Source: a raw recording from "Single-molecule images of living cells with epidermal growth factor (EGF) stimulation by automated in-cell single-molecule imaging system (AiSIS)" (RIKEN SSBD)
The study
The dataset has one short movie per well from the inner 60 wells of a 96-well plate, imaged in sequence on one day (inferred from file names); 33 wells are available here. In the group's paper on this system, serum-starved CHO-K1 (Chinese hamster ovary) cells expressing human EGFR-GFP were found, focused and imaged automatically, and a robot added EGF (up to 60 nM) or mock solution.

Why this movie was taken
It is the single field from well C5 (inferred) in this automated collection. Its EGF dose or mock status and the time since addition are unknown; no addition is recorded during the movie. Grey is EGFR-GFP in the basal plasma membrane, seen by TIRF with 488 nm light (label and optics inferred). A spot can be one receptor, a cluster or unresolved neighbours. One panel, 512 x 512 pixels, 37 µm across; 100 consecutive frames 33 ms apart, 0 to 3.3 s. The 8-bit scaling prevents brightness comparison between movies and may clip the brightest spots. Frames were lightly smoothed and shown at one fixed contrast, without time binning or photobleaching correction.

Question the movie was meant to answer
How are EGFR-GFP spots distributed on the basal membrane, and how do their positions, number and brightness behave over 3.3 s?

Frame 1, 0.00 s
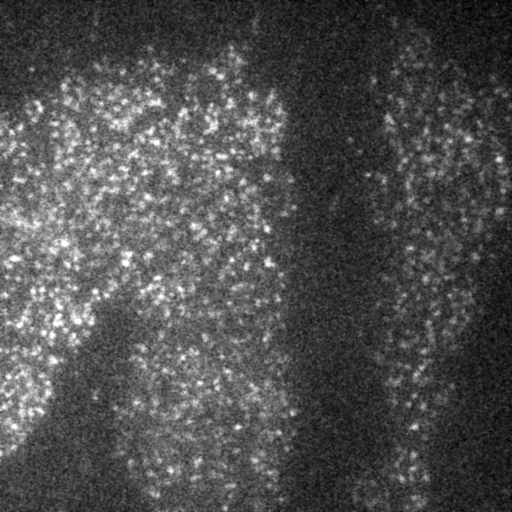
The CHO-K1 cells hold human EGFR-GFP in the plasma membrane pressed against the glass, where TIRF reveals single receptors and small groups. EGFR is a single-pass receptor tyrosine kinase. Other work shows that it diffuses as monomers and some preformed dimers; EGF favours dimers and larger clusters whose kinases phosphorylate each other's tails, recruit adaptors such as Grb2, slow down, and can enter clathrin-coated pits. Over 3.3 s the recording can follow receptor diffusion, pausing and spot brightness, but it is too short to follow most of the endocytic cycle.

At the start, receptors occupy the adherent membrane as hundreds of discrete spots, with almost none on the cell-free glass. The larger adherent area, perhaps more than one touching cell, carries densely packed receptors over a diffuse haze, probably of unresolved or fast-moving molecules. Its neighbour across the gap has fewer, dimmer spots, which could mean lower expression or looser contact with the glass. Spot brightness varies, and some of the brightest lie near cell margins; these may be clusters, receptors gathered at pits, or simply overlapping neighbours. Receptors have not collected into a few large patches, but this alone cannot tell whether EGF is bound, and mobility needs later frames.

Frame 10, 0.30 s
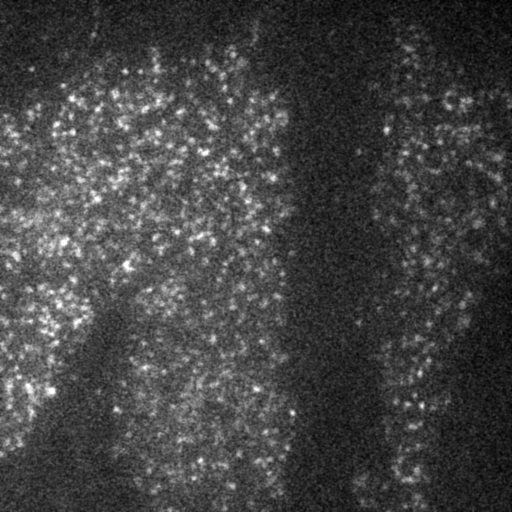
The receptors are reshuffling within a membrane whose footprint stays put: both cells keep their outlines, while about two thirds of the brighter spots in the larger area can no longer be matched after 0.3 s. Lateral diffusion explains this speed. The spots that can be followed from exposure to exposure spread at only about 0.05 µm²/s, a figure biased toward slow receptors; for EGFR-eGFP in resting CHO cells, other work gives about 0.1 µm²/s (PMC6650801). At these rates a receptor wanders 0.25 to 0.35 µm in 0.3 s, about half the spacing between neighbours here, so crossings and overlaps also make spots seem to merge, split or flicker. Some spots vanish sooner than this diffusion allows, probably faster receptors or GFPs going dark.

Not all receptors move this freely. A bright group beside the notch between the two lobes stays in place while its shape shifts between paired and elongated, probably a few receptors held in a cluster, a pit or a membrane fold. EGF-bound dimers could be slowed like this, but so could unliganded receptors.

The larger area's haze is about a fifth dimmer and its spots somewhat sparser, more likely from GFP bleaching than from internalisation, which takes far longer.

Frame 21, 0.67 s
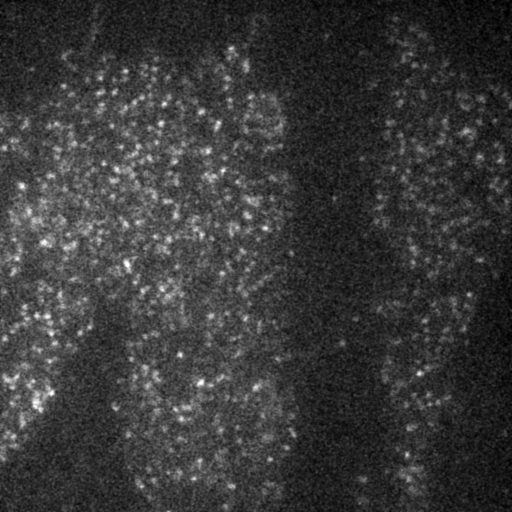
Receptors keep mixing by lateral diffusion, but a slower population now stands out. Most spots in the crowded interior cannot be matched across this 0.37 s, whereas roughly one in eight of the followable spots barely moves, including several near the edges of the larger area. One of these, near the far margin, has kept its place since the start. Such receptors are probably confined by the cortical actin meshwork, clusters or coated pits; other work finds EGFR switching between free, confined and immobile states even without ligand (PMC4648588). At this density another receptor can also wander into a vacated place by chance.

The group beside the notch holds its position. It loosens and loses about a third of its light around 0.60 to 0.63 s, then partly recovers by 0.67 s as a tighter spot. That dip suggests a few GFPs blinking, or receptors exchanging at a retaining site, rather than endocytosis.

Spots and haze thin out gradually in the larger area and slightly in its neighbour, while the outlines stay put. This extends the earlier dimming and again fits bleaching. With the EGF status unknown, slow spots cannot be read as activated receptors.

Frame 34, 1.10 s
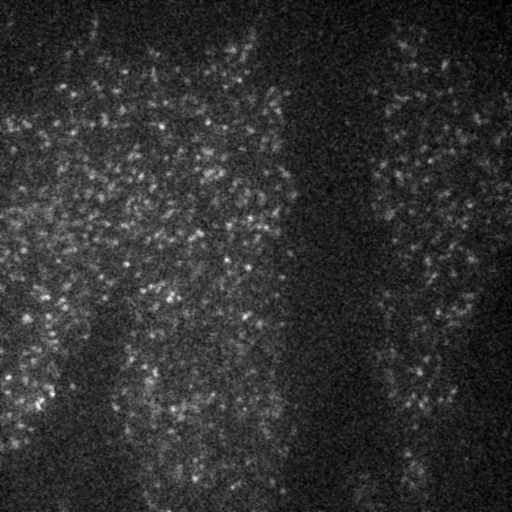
Two behaviours now coexist on the same membrane: most interior receptors are again unmatched after 0.43 s, as free diffusion predicts, while a few sites keep their receptors. The group beside the notch has now held its place for 1.1 s but has shrunk from a bright, elongated shape to a dimmer, compact spot, as if a GFP bleached or a receptor left while at least one stayed. A bright pair at the margin of the lower lobe also stays put.

A second site, inside the larger area, brightens into a short streak around 0.87 to 0.97 s, then breaks up into dimmer spots by 1.10 s. Receptors probably converged or overlapped there briefly; dimerisation cannot be shown at this resolution.

The larger area keeps losing haze and bright spots, more than its dimmer neighbour. Its remaining spots stay sharp and its outline holds, so bleaching remains likelier than lost focus or detachment.

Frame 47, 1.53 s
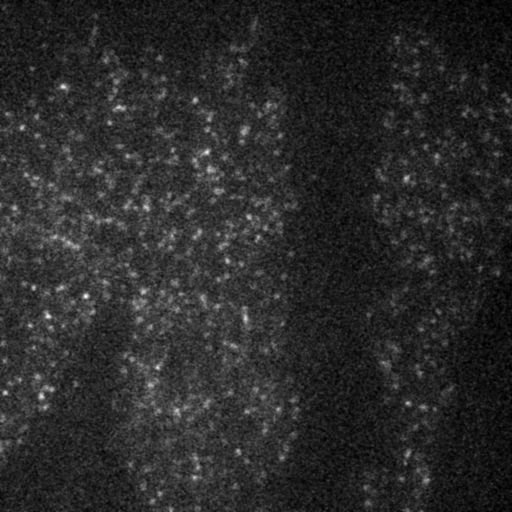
Free diffusion still dominates, with most interior receptors unmatched after 0.43 s, but slow receptors persist at several places. A spot near the far margin of the larger area keeps its position and stays as bright as at the start, while an elongated one between its middle and the gap changes shape as if its few receptors rearrange or blink. Another patch, roughly 2 µm across, stays bright while its spots reshuffle, so it may briefly retain passing receptors. The group beside the notch is different: its last compact spot fades between 1.20 and 1.33 s and does not return, so its remaining GFPs bleached or its receptors left.

Receptors also line up in the interior of the larger area. From about 1.17 s, faint segments 2 to 4 µm long appear along one diagonal that runs down toward the notch, first at its near end (1.17 and 1.33 to 1.40 s), then at its far end by 1.53 s. A diffusing receptor would smear only about 0.1 to 0.2 µm per exposure, so the segments need several receptors. Because they share an axis, one membrane fold or tubule lit along different stretches is likelier than two chance alignments or a carrier that jumped.

Haze keeps fading within stable outlines, consistent with bleaching. Spots in the lobe beyond the notch now thin faster than those in the interior, for a reason this movie does not show.

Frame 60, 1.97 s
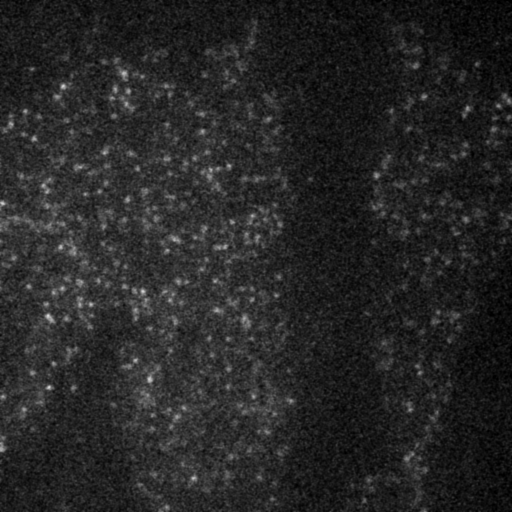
A fold, ridge or tubule now looks more likely than chance alignment for the line of receptors in the interior of the larger area. The diagonal seen at 1.53 s strengthens around 1.67 to 1.80 s, now spanning about 4 µm along the same axis as the earlier segments, and stays on that axis to within about 0.2 µm while its bright beads rearrange. By 1.97 s it has loosened into a row of separate spots. Receptors moving independently should blur a chance line within about half a second, so something elongated probably held them or brought them close to the glass. A moving tubular carrier is possible but less likely, since the line shows no clear sideways travel.

The 2 µm patch gathers a very bright spot at 1.67 s, then loosens by 1.97 s, consistent with temporary overlap or retention. The spot near the far margin and the elongated one toward the gap still hold their places. Elsewhere receptors keep reshuffling and the haze fades further within stable outlines. The lobe beyond the notch has lost most of its haze and about two thirds of its spots, against about half of the spots in the interior; faster bleaching there or membrane sitting farther from the glass would both do this.

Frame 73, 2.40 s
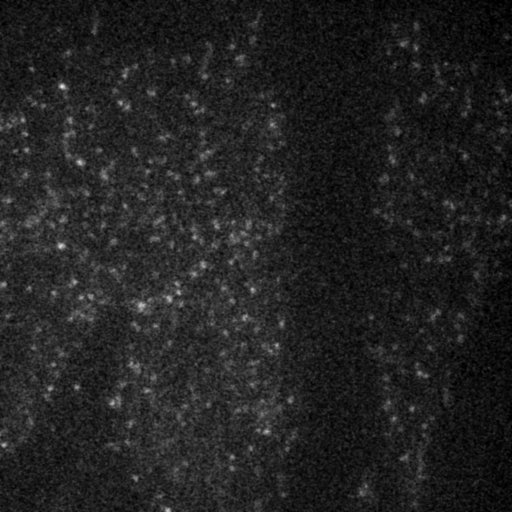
Receptors now mark several narrow membrane structures, supporting the idea that elongated folds or tubules contribute to the earlier lines. In the larger area's interior, a loose chain seen from about 2.20 s becomes a curved line roughly 3 µm long by 2.40 s, ending at a bright spot. Its rough shape outlasts the individual beads, so several receptors may share a fold or tubule near the glass; chance alignment remains possible. A second chain forms just above the notch: scattered spots there fall into a diagonal row about 5 µm long by 2.40 s. Two thin processes reaching onto the glass from the larger area's edge, probably filopodia or retraction fibres, have held their places since the start, with receptors along them.

The 2 µm patch that had kept its receptors since about 0.6 s loses its extra brightness during this interval, so retention there was temporary. A receptor site near the notch disappears from 2.17 to 2.23 s and is back by 2.27 s in nearly the same place, consistent with blinking or exchange at a confining site. Most interior receptors again cannot be matched, and spots and haze keep thinning within stable outlines, as diffusion and bleaching predict.

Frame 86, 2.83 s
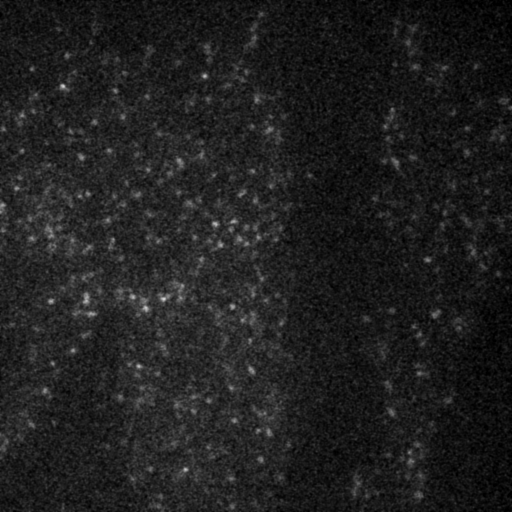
Receptors in the larger area share an elongated structure above the notch between its lobes, the strongest case yet for a fold, ridge or tubule. The diagonal chain about 5 µm long, already present at 2.40 s, tightens by 2.53 to 2.63 s and persists to 2.70 s while its beads rearrange. Near 2.73 to 2.77 s its outer arm loses receptors and the part nearer the notch becomes a wavy, flatter line about 2 µm long; at 2.83 s a looser band of spots still occupies that stretch. Freely diffusing receptors would not hold a line that long, so the membrane there is probably folded or ridged, and the change of shape may mean that it bent, slid or partly left the evanescent field.

The curved line noted at 2.40 s loosens from about 2.43 s and is gone by 2.53 to 2.60 s, so chance alignment now looks likelier for that one.

A beaded process at the larger area's edge lasts throughout, fitting a filopodium or retraction fibre, and the spot near the far margin remains confined. Most interior receptors still reshuffle, and spots and haze thin as bleaching continues.

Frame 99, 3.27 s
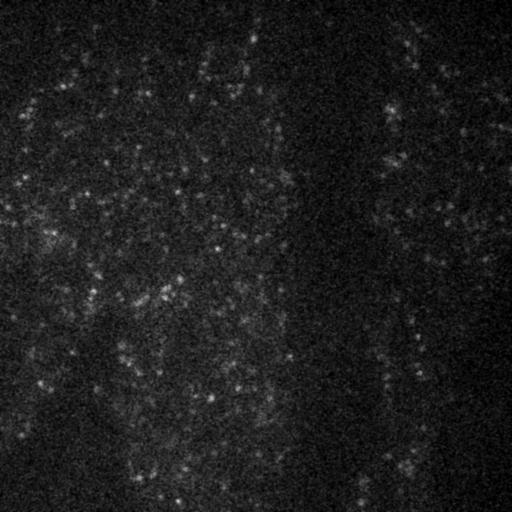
Receptors above the notch still share an elongated site: a band about 4 µm long persists from 2.83 to 3.27 s while its beads rearrange and merge. Since 2.0 s this site has lost less than a tenth of its signal while the interior beside it has lost about a third, so its receptors are bleaching more slowly, being replaced by unbleached ones, or being brought closer to the glass. Because it borders the notch between lobes, an edge fold or ridge seems likelier than a moving carrier. Another receptor group sits on the opposite side of the notch and has stood out since about 2.0 s. A diffuse patch about 2 µm across, farther up from that side of the notch, brightens while its surroundings fade, so receptors or membrane are gathering near the glass there too.

The neighbouring cell retains two receptor groups along its margin facing the gap. The spot near the larger area's far margin remains fixed and is still as bright as at the start, unlike its surroundings. An interior spot already present by 2.83 s flares at 2.90 to 2.93 s and dims by 3.00 s, too brief to separate overlap from clustering.

Most other receptors reshuffle as diffusion predicts, and spots and haze have thinned since the start within stable outlines, probably through bleaching. Receptors combine fast mixing with local retention, but neither EGF binding nor endocytosis is demonstrated.

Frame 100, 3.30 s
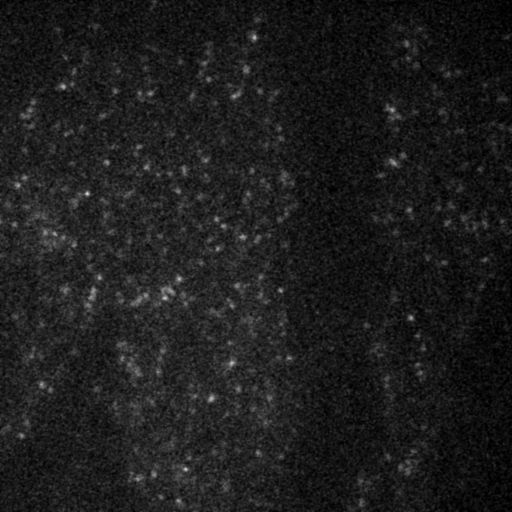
Receptors have had only one 33 ms exposure to move, and now nearly nine in ten of the brighter spots in the larger area can be matched, against about a quarter across the preceding 0.43 s. Their typical step is about 0.07 µm, partly localisation error and far less than the spacing of roughly 0.9 µm between neighbouring spots. This supports lateral diffusion, rather than noise alone, as the main reason matches were lost before, although dim spots still come and go.

The band above the notch keeps its separate segments and bright end spot while its beads change shape slightly. The group on the other side of the notch, the diffuse patch above it and the neighbour's two margin groups also remain. Some receptor spots dim or brighten in place. Photon noise, GFP blinking or brief overlap could explain this, so it is not evidence of dimerisation or internalisation. The movie ends with mobile and retained receptors coexisting, and EGF status still unresolved.

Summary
EGFR-GFP in the membrane on the glass appears as single receptors, clusters or unresolved neighbours. In other work, EGFR switches between free, confined and immobile states even without ligand, and EGF shifts it toward the immobile one (PMC4648588). At 0.00 s, nearly 600 spots crowd the larger adherent area over a haze, while the neighbouring cell has about 120, somewhat dimmer. Across gaps of 0.3 to 0.4 s only about a quarter to a third of the brighter spots can be matched, against nearly nine in ten across one 33 ms step, as lateral diffusion predicts. Followable spots spread at about 0.05 µm²/s, a figure biased toward slow receptors; roughly one in eight barely moves.

Some sites hold receptors longer. A spot near the far margin stays for the whole movie. The bright group beside the notch lasts until about 1.3 s, a 2 µm patch in the interior from about 0.6 to 2.0 s, a diagonal line from 1.17 to 1.97 s, and a line or band above the notch from 2.40 to 3.30 s. Spots fall to about a third and haze further still, probably mainly by bleaching; the outlines hold.

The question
Partly answered. The receptors are spread widely but unevenly: densely in the larger area, sparsely in the neighbour and almost absent from the glass (0.00 s). Comparing 0.00 with 0.30 s shows positions reshuffling, while 2.83 and 3.30 s show a few retained sites. Spot number in the larger area falls from about 580 (0.00 s) to 280 (1.97 s) and 200 (3.30 s). Individual sites also dim, recover or flare: the notch group loses about a third of its light near 0.60 s and partly recovers by 0.67 s, and an interior spot flares at 2.90 to 2.93 s.

Full tracking would be needed for the distribution of diffusion coefficients, and step-size analysis for receptors per spot. Bleaching prevents reading the fall as internalisation. Ligand status, dimerisation and endocytosis remain unresolved.

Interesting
1. Receptors form lines or bands 2 to 5 µm long on both sides of the notch: a diagonal from 1.17 to 1.97 s, and a band from 2.40 to 3.30 s whose signal hardly falls after 2.0 s while the interior beside it loses about a third. Folds, ridges or tubules converging on the notch could hold receptors or bring membrane closer to the glass. I am fairly sure of these two, less of the brief curved line near 2.40 s, which may be chance. Imaging a second membrane dye would test this.

2. The spot near the far margin is as bright at 3.30 s as at 0.00 s, more than twice a typical late spot, although its surroundings fade severalfold. It could be a site that keeps exchanging bleached receptors for fresh ones, an unusually long-lived GFP, or a photostable particle that is not EGFR-GFP. Bleaching that one spot and watching for recovery, with untransfected cells as a control, would separate these.

3. The lobe beyond the notch loses nearly all its haze and about two thirds of its spots by 1.97 s, against about half of the spots in the interior and about 40% in the neighbour. Uneven illumination, faster bleaching or local lifting could explain it; I am sure of the difference, not its cause. Fixed cells, a uniform dye and interference reflection imaging would help.

